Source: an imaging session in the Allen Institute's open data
# Deep visual cortex in a mouse that stopped answering

On the day it first saw a new set of photographs, a trained mouse all but gave up its task. It was meant to lick for water whenever the picture changed, and it did so for 7 of 336 changes. It seldom ran, and over the hour its fidgeting died away and its pupil narrowed.

The session therefore shows what the deep excitatory cells of primary visual cortex do as arousal drains away. Their activity halved, largely in step with the fidgeting, and the surrounding tissue began to ring at about four cycles per second. Yet they marked each change of picture as clearly, in proportion, at the end as at the start. Some unanswered changes made the animal twitch, and the cells then stayed active for seconds. Their usual picture code failed most clearly at peak arousal, when the mouse ran with its eye turned aside.

## The circuit and the experiment

Primary visual cortex receives the eye's signals through the thalamus. Its deep pyramidal cells combine that input with activity from the layers above, and send the result to other cortical areas, the thalamus and the midbrain. The 181 cells followed here lay 375 µm below the surface, probably in upper layer 5, in a patch about 350 by 400 µm. They belonged to a four-month-old male whose excitatory neurons made the calcium indicator GCaMP6f. It stood on a running wheel, its head fixed under a two-photon microscope.

Two signals matter. "Cell activity" means the summed size of the calcium transients detected in cell bodies, a measure that favours bursts and misses many single spikes. The "neuropil" is the mesh of axons and dendrites between the cell bodies, whose glow pools the activity of many excitatory neurons, near and far.

One of eight photographs appeared for a quarter of a second every three quarters of a second. It repeated, typically about a dozen times, until another replaced it. Occasionally a flash was left out. Five minutes of grey screen came before and after the hour of pictures, and ten showings of a short film closed the session.

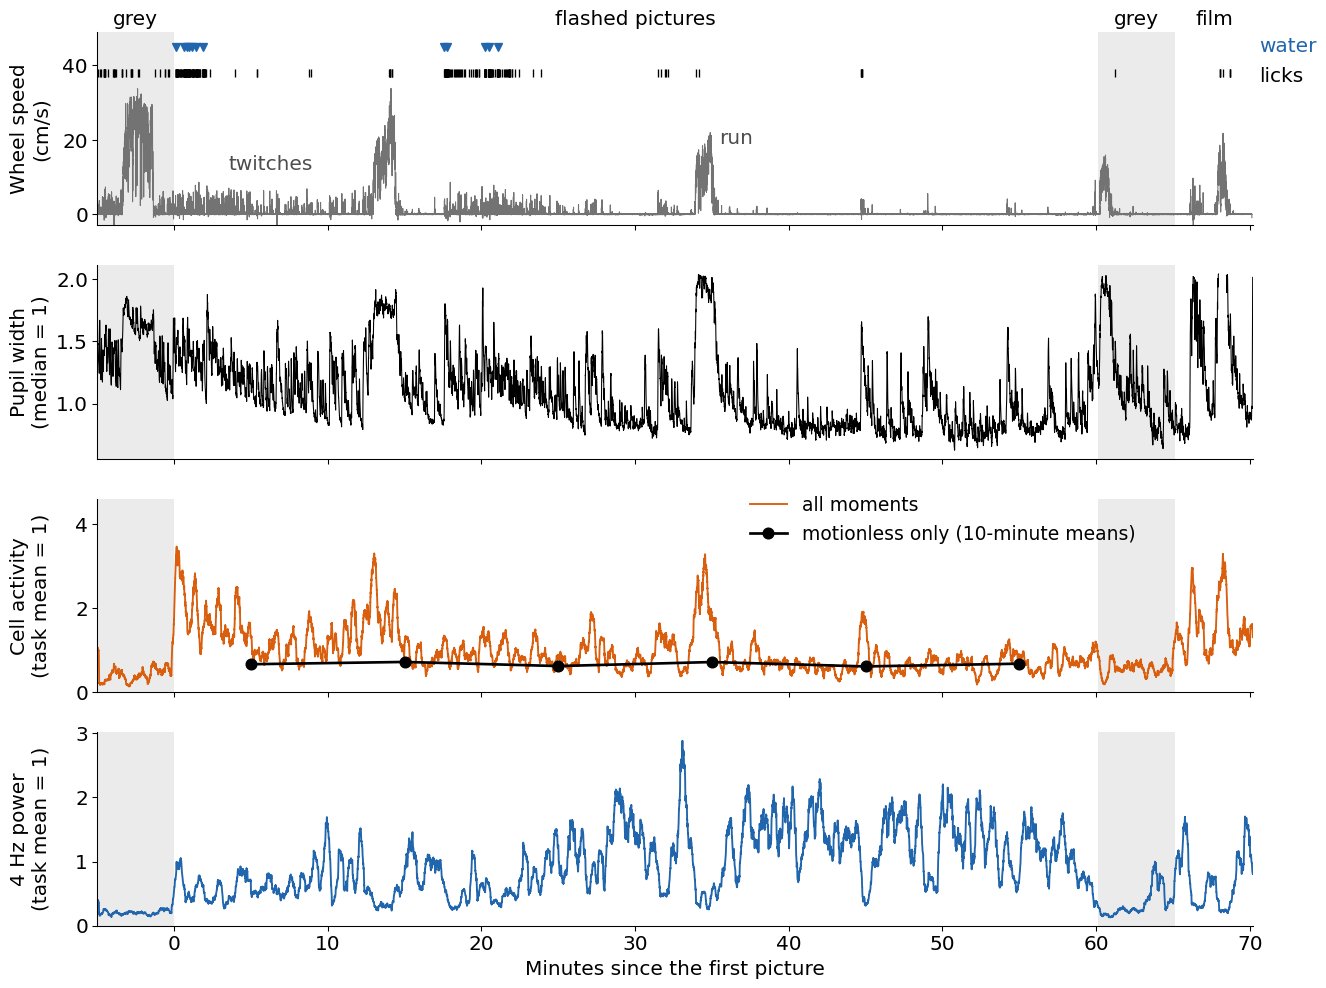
The mouse received five free rewards at the start and earned its last in minute 21. It ran only twice during the pictures, for under three minutes in all. Otherwise it rested, though at first it often twitched the wheel by a centimetre or two. Between the first and last ten minutes its resting pupil lost a third of its width. Below, "narrow" and "wide" during the pictures mean the lowest and highest thirds of resting pupil size, taken as a sign of arousal.

Of the 181 cells, 143 (79%) distinguished among the pictures, and about half of those had only one picture that drove them above half their best response. Responses typically peaked 0.2 seconds after picture onset. They were sparse: about seven cells produced a transient on an average flash, and a typical selective cell did so on only 11% of flashes of its favourite. Together, the cells' fluorescence identified the picture on 79% of held-out flashes, where guessing gives 12.5%. The neuropil alone managed 69%, so this information was widespread in the tissue.

## As the pupil narrows, the tissue rings at 4 Hz

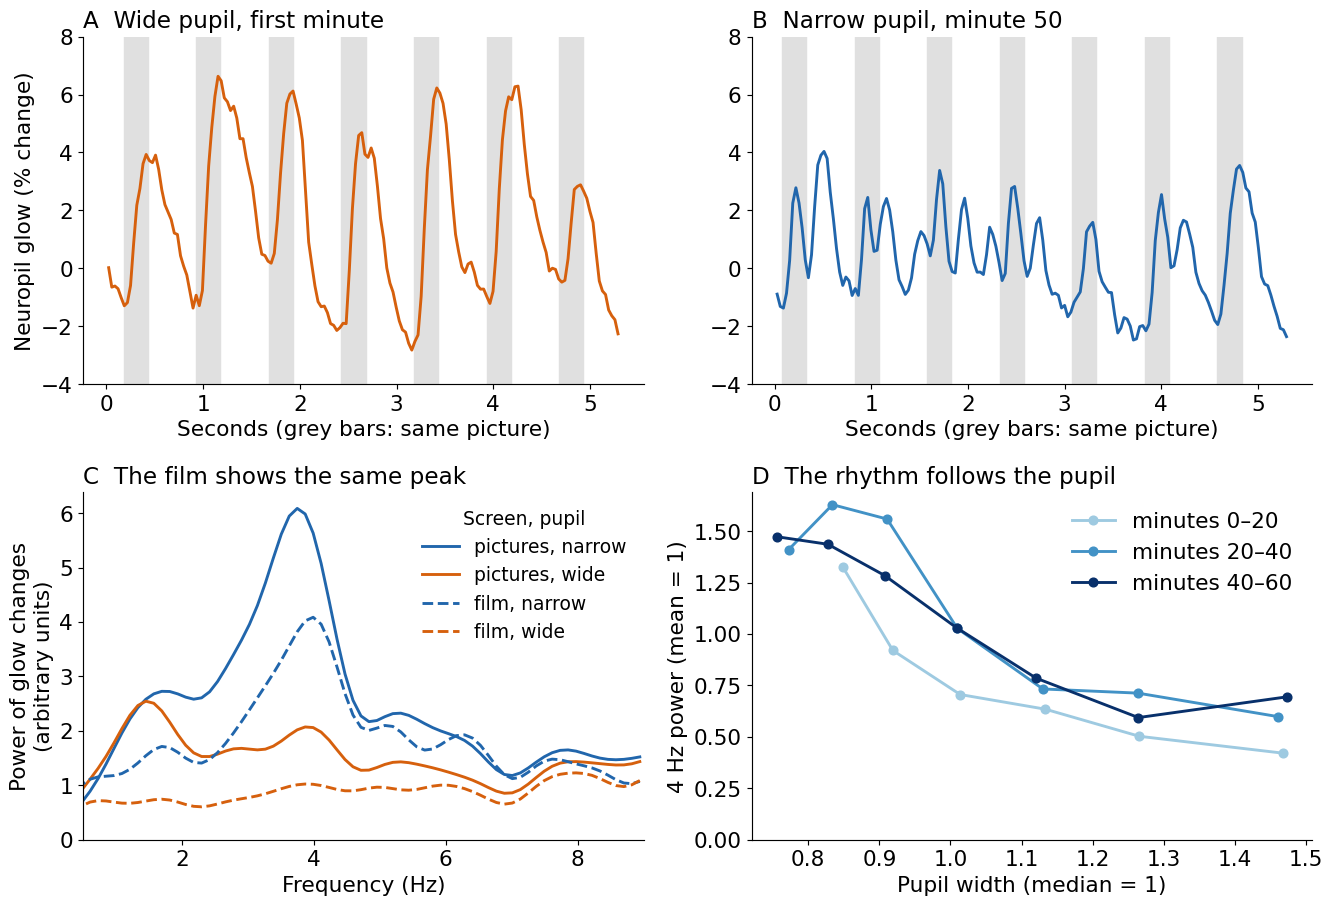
In the aroused mouse, each flash raised one smooth wave in the neuropil (A). With a narrow pupil, the same picture could set off two or three sharp waves, about a quarter of a second apart (B, a clear example). Multiple peaks followed 22% of flashes when the pupil was narrow, 3% when it was wide and almost none during running. The picture favoured by the most cells was also the best trigger, producing multiple peaks on half of its narrow-pupil flashes.

Beyond the average response to each picture, the tissue's fluctuations peaked at 3.7 Hz. Power in the surrounding band was 2.6 times greater with a narrow pupil than with a wide one, or 2.2 times at the same point in the session (D). Opposite sides of the patch rose and fell together, with a correlation of 0.77. Cell bodies appeared to take part, producing 2.3 times as much activity at the crests as in the troughs, although stray neuropil light may inflate that figure.

The stimulus could have imposed such a rhythm, since the onset and offset of a flash are also a quarter of a second apart. But the film, which has no regular flashes, brought out a peak at 4.0 Hz, with about three times more power in the five showings with the narrowest pupil than in the other five (C). Brain movement is an unlikely source too. It was much smaller at rest than during running, and was almost uncorrelated with the rhythm.

Vision nevertheless fed the rhythm. With a narrow pupil, power was halved on a grey screen, and it halved at once when a single flash was omitted. A change of picture, despite driving the cells harder, produced 26% less rhythmic power than a repeat. Ringing went with a modest loss of information: among narrow-pupil repeats, the cells identified the picture on 67% of flashes with multiple peaks and 75% of the rest.

Other work has described 3–5 Hz oscillations in mouse visual cortex that reduce visual responses (Einstein and colleagues, 2017), and has tied them to the loop between thalamus and cortex (Nestvogel and McCormick, 2022). That loop is a plausible source here, and may slip into alternating bursts and pauses when low arousal lets a flash set it off. The strain could contribute, since a minority of such mice have abnormal cortical discharges (Steinmetz and colleagues, 2017). Similar oscillations also emerge as a stimulus becomes familiar (Gao, Lim and Chubykin, 2021). In this mouse the pupil was the stronger predictor. Still, at equal pupil size, power after minute 20 was 20 to 40% higher than in the first ten minutes. Fewer twitches explain part of that, and familiarity perhaps the rest.

## Stillness and elapsed time lower activity in different ways

Between the first and last ten minutes, cell activity during flashes fell by 52% in the resting mouse, and the neuropil's flash response fell by 45%. Both could reflect fading novelty, since upper-layer excitatory cells respond more to novel than to familiar pictures in this task (Garrett and colleagues, 2020). But the two declines had different correlates.

The cells' transients followed arousal, and above all the small movements that came with it. At the same point in the session, they were 1.8 times greater with a wide pupil than with a narrow one (95% interval 1.6 to 2.0). But 81% of wide-pupil flashes came within two seconds of a twitch, and without those the ratio was only 1.3. Flashes near a twitch made up 78% of the first ten minutes' rest and 7% of the last. Allowing for them shrank the hour's decline from 52% to about 20%. In motionless moments, scarce at first, no decline was detectable (last-to-first ratio 1.0, interval 0.8 to 1.3; black points in the first figure).

The neuropil's flash response mostly followed the clock. Its wide-to-narrow ratio was 1.01, and it fell by a quarter even in the motionless mouse. The average quick rise in cell-body fluorescence at each flash behaved much the same, while the steady glow of both rose with the pupil. So restless moments seem mainly to have added large, lasting transients on top of a flash response that was fading for another reason.

A fading indicator is a poor explanation. Baseline brightness dropped only 3%, noise was unchanged, and a run in minute 34 lifted both signals above their averages for the first ten minutes.

Running raised activity only when there was something to see. Compared with nearby rest, cell activity was 1.7 and 2.8 times higher in the two runs during pictures, and 2.3 times higher in a run during the film. In the two runs on a grey screen, the ratios were 0.9 and 0.5, so shaking the brain did not by itself raise activity. Twitches differed, nearly doubling activity even on grey.

One plausible account is that repeated exposure weakens the drive into this layer, while signals that accompany movement and arousal set how readily its pyramidal cells burst. This is a guess, because neuropil is not a pure measure of input, and no familiar pictures were shown for comparison.

## The change signal survives, and carries a minute of history

The first flash of a different picture evoked twice the cell activity of a late repeat (95% interval 1.85 to 2.2), or 1.4 to 1.7 times with stray neuropil light removed more strictly. The ratio hardly depended on state. It was 2.1 with a narrow pupil and 2.0 with a wide one, and it was still 2.0 in the second half hour, when the mouse earned nothing. Among the 143 selective cells, 51 responded reliably more to the first flash of their favourite than to its repeats, and only 6 did the reverse. The population distinguished a change from the flash before it with 75% accuracy, on changes with no licking nearby. The mouse's silence was thus not due to a missing signal in this part of cortex.

The cells also kept a longer record. A picture returning after more than 100 seconds evoked 31% more activity than one returning within 40 seconds (95% interval 8 to 57%), allowing for picture identity, pupil and time in the session. The neuropil showed a similar 24% gain. The trace of a picture therefore outlasted several intervening pictures. By contrast, the number of times the outgoing picture had repeated made no detectable difference.

An omitted flash drew almost no response of its own. Activity sank to about 40% of its level during flashes, and only two cells showed a rise, about what chance would give. The flash after the gap was 26% stronger than an ordinary repeat.

These results fit adaptation of the particular pathways that each picture uses, with partial recovery in a second or so and a remainder that takes a minute or more. Depressing synapses can reproduce change responses in this task (Hu and colleagues, 2021), and they would work whether or not the animal cared about the outcome. The adaptation could lie in these cells' own inputs or be inherited from earlier stages.

## Unanswered changes can rouse the animal, and twitches mark long responses

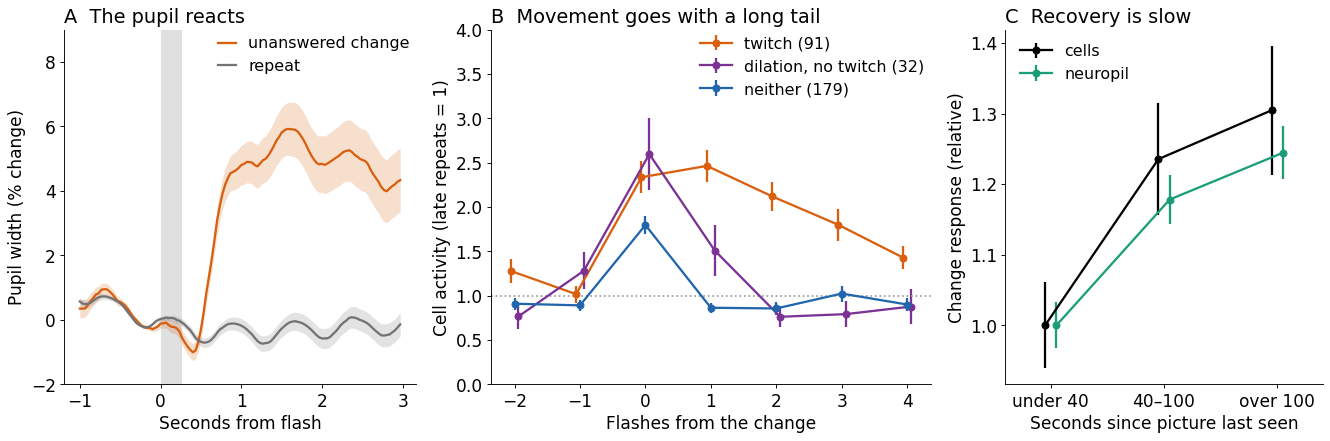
The mouse reacted to more changes than its licking suggested. Across 302 changes without licking or running, the pupil widened by 5.2% on average, starting about half a second after the new picture appeared (A; bands and bars show standard errors). After repeats it narrowed by 0.5%. A dilation of more than 10% followed 24% of changes and 10% of repeats. When the mouse had been motionless, a twitch came within a second of 21% of changes and 5% of repeats. The pupil reaction continued at nearly the same size after the last reward.

The pupil's light reflex may contribute, because the average reaction ranged from a 2% narrowing to a 9% widening depending on the incoming picture. But a simple brightness effect should cancel when the two directions of a switch are averaged, and 26 of the 28 picture pairs still gave a net dilation.

How long the cells stayed active went with movement more than with dilation (B). On the 179 changes with neither a twitch nor a large dilation, their activity went from 1.8 times the late-repeat level on the first flash to 0.9 on the second and third. Adaptation was essentially complete after one exposure. On the 91 changes with a twitch in the next 2.5 seconds, the sequence was 2.3, 2.5 and 2.1, and activity was still raised three seconds later. A large dilation without a twitch, on 32 changes, gave 2.6, 1.5 and 0.8: a strong start but no long tail. The twitch's effect held after allowing for pupil, time and the first response. Twitches during repeats also raised activity, 1.6-fold.

Averaged together, these trials would look like gradual adaptation over several repeats, speeding up through the hour. In this mouse, much of that curve was a mixture of one-step adaptation and movement, which followed 60% of changes in the first twenty minutes and 5% in the last twenty. The slow recovery described earlier (C) is a separate effect, governing the size of the first response.

A stronger cortical response in the first 0.3 seconds, before the pupil widened, modestly predicted a larger dilation (correlation 0.22 for cells, 0.31 for neuropil). A strong change signal may recruit motor and arousal systems, which then excite the cortex in return. But a shared cause could drive both, and twitches may simply mark the strongest arousals.

## The picture code depends on where the eye points

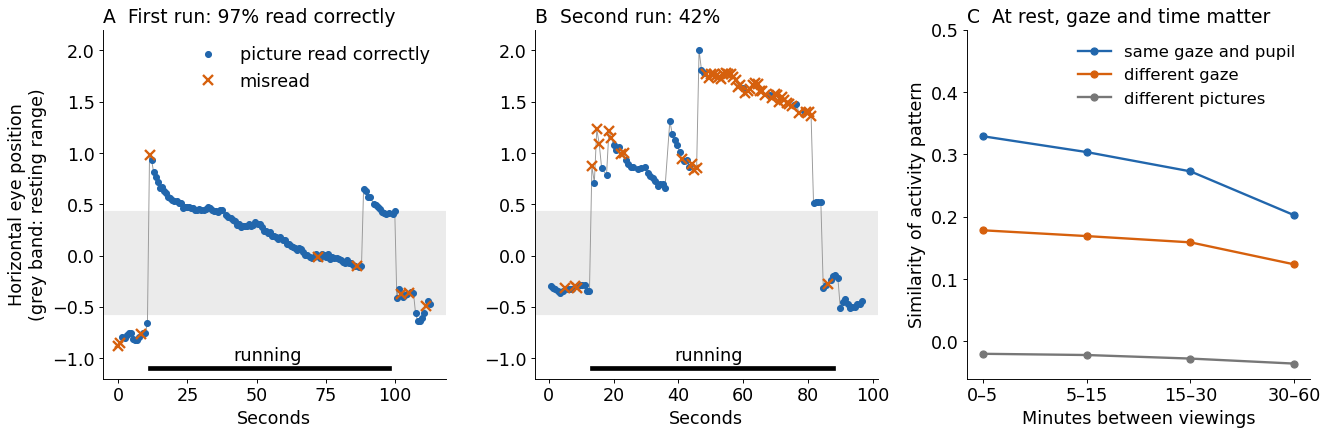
The two runs formed a natural experiment. In the first, the patterns that the cells used during the rest of the session identified the picture on 97% of 113 flashes (A). In the second, with a similarly wide pupil and even more activity, they succeeded on only 42% of 83 flashes (B).

The conspicuous difference was the eye. During the first run it stayed in or near its resting range. During the second it jumped sideways, and for over half a minute it sat about one and a half times the width of that range away from centre. Accuracy there fell to 20%, mostly on three pictures that had been read almost perfectly in the first run. It recovered when the eye came back, as the run ended. The brain shifted in both runs, and hardly further when the eye jumped. The neuropil, which should be less sensitive to small shifts of focus, failed in the same way, dropping from 90% to 46%.

The likely mechanism is simple. Each cell views a small region of the retina, so turning the eye hands it a different part of the photograph. A cell's "favourite picture" would then be a favourite local feature at one direction of gaze.

This evidence rests on one episode, but the resting mouse supplied an independent check (C). For viewings of the same picture less than five minutes apart, activity patterns correlated at 0.33 when gaze and pupil matched, and at 0.18 when gaze differed by roughly half the resting range or more.

Gaze did not explain the slower drift. With gaze and pupil matched, similarity still fell from 0.33 to 0.20 for viewings 30 to 60 minutes apart. Among selective cells, 66% kept the same favourite from the first half hour to the second, compared with 75% between interleaved sets of viewings. Changes in behaviour are known to masquerade as drift in visual cortex (Sadeh and Clopath, 2022). Here an ordinary shift of gaze altered the pattern about as much as the passage of most of an hour. The drift itself could reflect plasticity with new pictures, uneven adaptation or a change of focus, since the tissue also slid about 10 µm sideways.

## Preferences are intermingled and fluctuations weakly shared

Cells with the same favourite were scattered across the patch. The similarity of two cells' picture preferences averaged 0.06 at separations of 25 to 50 µm, and also 0.06 beyond 200 µm. Only pairs closer than 25 µm were more alike, at 0.15, and at that distance their light can mix. This fits the intermingled arrangement known in rodent visual cortex.

Flash-to-flash fluctuations were weakly shared. Their correlation fell from 0.05 among neighbours to 0.03 among distant cells. Cells with the same favourite looked more tightly coupled, at 0.07 against 0.03, but largely because the same picture made both active. With every picture weighted equally, the figures were 0.05 and 0.04. Swings in arousal or gaze could produce so small an excess.

## What this session adds

These are observations from one patch of cortex in one mouse, and arousal was inferred from the pupil and never manipulated. Why the mouse stopped working is unknown, and seven successes are too few to compare detected with missed changes.

Within those limits, the deep cells kept two things as the animal withdrew: the identity of the picture, still read correctly on 74% of narrow-pupil flashes against 85% of wide-pupil ones, and an emphasis of up to twofold on what had just changed. A narrow pupil went with 4 Hz ringing, and small movements went with how much the cells fired and how long a change response lasted. Two effects that could pass for learning about new pictures, smaller totals of transients and faster adaptation, were here largely accounted for by the animal falling still.

